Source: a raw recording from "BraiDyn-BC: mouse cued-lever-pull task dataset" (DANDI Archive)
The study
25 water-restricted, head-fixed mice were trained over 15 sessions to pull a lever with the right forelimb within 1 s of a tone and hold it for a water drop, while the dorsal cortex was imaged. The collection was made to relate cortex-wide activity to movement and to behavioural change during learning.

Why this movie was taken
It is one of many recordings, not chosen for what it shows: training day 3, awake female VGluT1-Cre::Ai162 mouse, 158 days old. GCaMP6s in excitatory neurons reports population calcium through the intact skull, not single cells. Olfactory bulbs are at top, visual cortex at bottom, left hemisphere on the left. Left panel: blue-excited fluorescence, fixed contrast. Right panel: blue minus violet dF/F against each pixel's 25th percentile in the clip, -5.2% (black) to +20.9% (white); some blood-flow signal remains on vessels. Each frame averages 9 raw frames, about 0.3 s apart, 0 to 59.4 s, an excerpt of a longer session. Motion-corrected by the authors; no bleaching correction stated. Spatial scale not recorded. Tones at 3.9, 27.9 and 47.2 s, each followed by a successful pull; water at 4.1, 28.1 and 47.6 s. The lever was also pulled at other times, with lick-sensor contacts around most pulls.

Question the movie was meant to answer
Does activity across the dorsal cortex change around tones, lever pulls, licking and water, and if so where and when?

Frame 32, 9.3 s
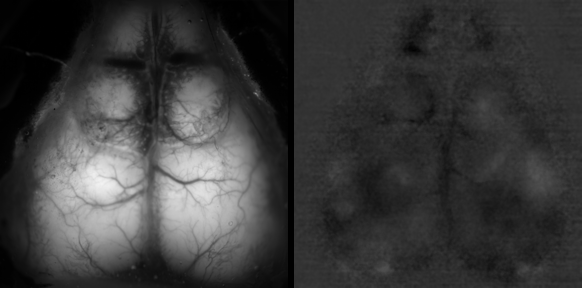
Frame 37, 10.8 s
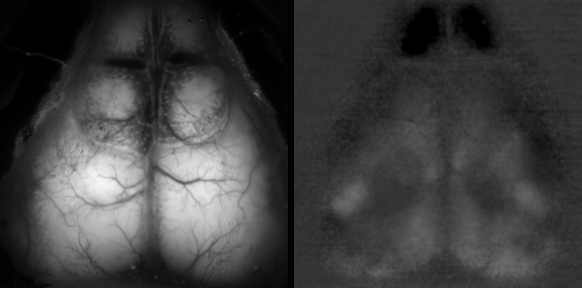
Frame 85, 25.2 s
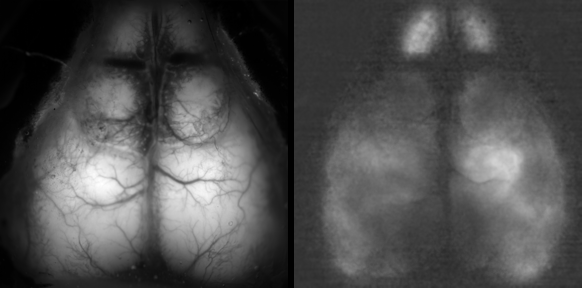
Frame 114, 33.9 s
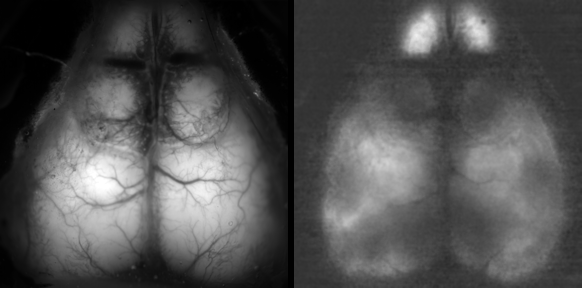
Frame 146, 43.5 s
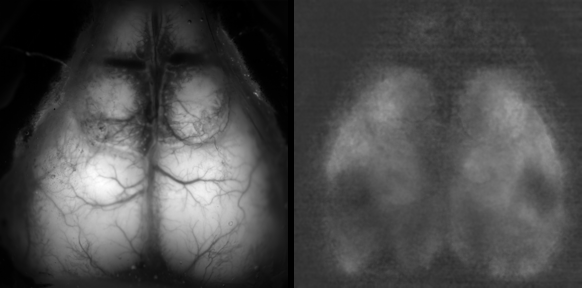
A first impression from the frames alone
Two of the three 'cued' pulls may be self-paced pulls that happened to meet a tone. Known from the record: the pull and tone share the 27.9 s mark, water came only 0.2 s after tones 1 and 2, and uncued pulls from 10.9 to 23.6 s recur every 3.9-4.6 s, so the 27.9 s pull fits that rhythm. Seen: frontal cortex was already recovering at 3.6 s, before tone 1. Inference: latencies this short leave little time for a learned reaction on day 3, so these rewards may be coincidences, which would explain why cued and uncued onsets look alike. Tone 3, with a 0.4 s delay, may be the only real reaction.

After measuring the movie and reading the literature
One rewarded "response" may have been self-paced
One of this mouse's three rewarded lever pulls came within a tenth of a second of the tone, probably too soon to be a reaction to it, but one minute of recording is too short to show how many of its rewards were lucky coincidences.

The test that would settle this, virtual tones matched for time since lever release across whole sessions, cannot be run on one minute. For tones 2 and 3 the excerpt holds no match at all: 0 of 9 uncued gaps lasted the 3.8 s at which those tones came. What follows concerns one mouse and three tones.

Premature pulls are penalised: the tone comes 3-4 s after a trial, and any pull in between adds another 3-4 s. This mouse pulled uncued after 2.3-3.7 s, so tones tend to arrive just when it would pull anyway. Pulls followed the tones by 0.1, 0.0 and 0.4 s. At tone 1's gap, 4 of 5 uncued gaps still running ended in a pull within 0.15 s. A tone-blind agent yields the observed latencies with p=0.11: not rejected, not shown.

The other task movies count against a wide claim. Two of three mice clearly pulled after real tones more than after virtual ones, and all three licked quickly after most tones, including the other day-3 mouse. Fast reactions are ordinary early in training, and 0.1 s pulls occur at 3 of 10 tones in one mouse. The first reader's latency argument therefore fails for tone 1. It survives for tone 2, where 1 mm of movement came within 0.1 s, seen at 0 of 22 tones elsewhere.

Lateral frontal cortex did brighten before tones 1 and 2, beyond 97-100% of quiet frames, and at 0 of 21 tones in the other movies. But uncued pulls of this mouse mostly lack the rise (1 of 9 shows it), and the two tones differ from them (p=0.018). That goes against reading these as ordinary self-paced pulls; expectation of the tone would fit as well. The regions were chosen after seeing the data, and tone 2 is unremarkable one frame earlier.

Projection and averaging matter. This is population signal, slow GCaMP6s, 0.3 s per frame, with residual blood-flow signal; the last frame could overlap a rounded tone time by 0.05 s. They limit timing but do not easily create a rise that began in earlier frames at tone 1. The excerpt was chosen around task events, so its 3 tones are not a session sample.

I judge tone 2 probably self-initiated (about 65%), tone 1 undecided and tone 3 unresolved. The cause of the frontal rise is untested.

The source paper gives the rule and response rates, and I found no latency distribution or chance rate. Mice timing self-initiated pulls to a 3 s lockout is published (PMC9671502). What is left is a caution about the 'successful trial' label.

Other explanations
(1) Fast true reactions, readied by expectation. For: other mice pull 0.1-0.2 s and lick 0.1-0.3 s after tones, including the other day-3 mouse; rec_16130885 has 3 of 10 pulls at 0.1 s and rec_16131046 one lick at 0.0 s, so 0.1 s is not too fast here; tones 1-2 differ from uncued pulls in frontal activity; a trained bimanual version has a latency mode near 160 ms. Against: <0.1 s at tone 2, 0 of 22 elsewhere. About 25% for both pulls, 55% for tone 1. (2) Learned timing of the 3-4 s interval, with the frontal rise as tone anticipation. Can hold with either account; mice learn a 3 s lockout. About 60% as the source of the rhythm; untested. (3) Lever already past 1 mm at the tone: excluded by the task rule; a smaller movement already under way is not. (4) Frontal rise as chance fluctuation: 0-3% of quiet frames, but two events, a post hoc choice of region and only 21% at tone 2 one frame earlier. About 35%. (5) Rounding of event times or frame edges: could give 0.05 s of overlap with the tone in the last frame; cannot easily turn tone 2 into a 0.16 s reaction.

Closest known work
Nearest opened: PMC9671502 (passages): uncued water-rewarded lever pulls under widefield imaging; 4 of 6 mice learned a 3 s lockout, with intervals peaking at 3 s, and cortical activity changes seconds before pulls. Same: self-paced pulling matched to a withholding time. Differs, and what is left as new: no tone there, so only the possible coincidence of such pulls with tones (1 of 3 here) is new. PMC12370711 (opened, passages): sound-cued bimanual pulls, latency mode about 160 ms in a trained mouse; no virtual-tone control seen. PMC12458481 (opened, passages): cued and self-paced lever presses in separate blocks (0.30 vs 6.0 s), similar press-aligned activity but cue-selective striatal neurons. Differs: striatum, block design. PMC13738511 / PMC13746218 (opened, abstract only): phase of spontaneous cortex-wide rotation at a randomly timed cue predicts whether the mouse pulls. Close in idea; the mouse dataset is not named in the text available and coincidental pulls are not addressed there. PMC12307678 (opened): source.

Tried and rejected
Latency-only argument (too fast for day 3): rejected, other mice react in 0.1-0.3 s. Common pre-pull frontal ramp in uncued pulls: not found (mean -0.02; 1 of 9). Virtual-tone rate of 44% at >=3 s: not matched for gap, from 3.6 s of recording; at 3.8 s there is no uncued gap to compare. Map correlations: uninformative (leave-one-out uncued -0.34 to 0.57). Bootstrap reusing the cued gaps: partly circular, replaced by the censored fit. Session-level simulation against 103 tones and 73 rewards: depends on an assumed bout length, not used. The mask drawn from the tone-2 map is circular for tone 2; the separately drawn lateral frontal box was used. Boxes in other mice were placed by eye; rec_16130885's tone at 0.1 s was too early to test. Resting movies have no tones.

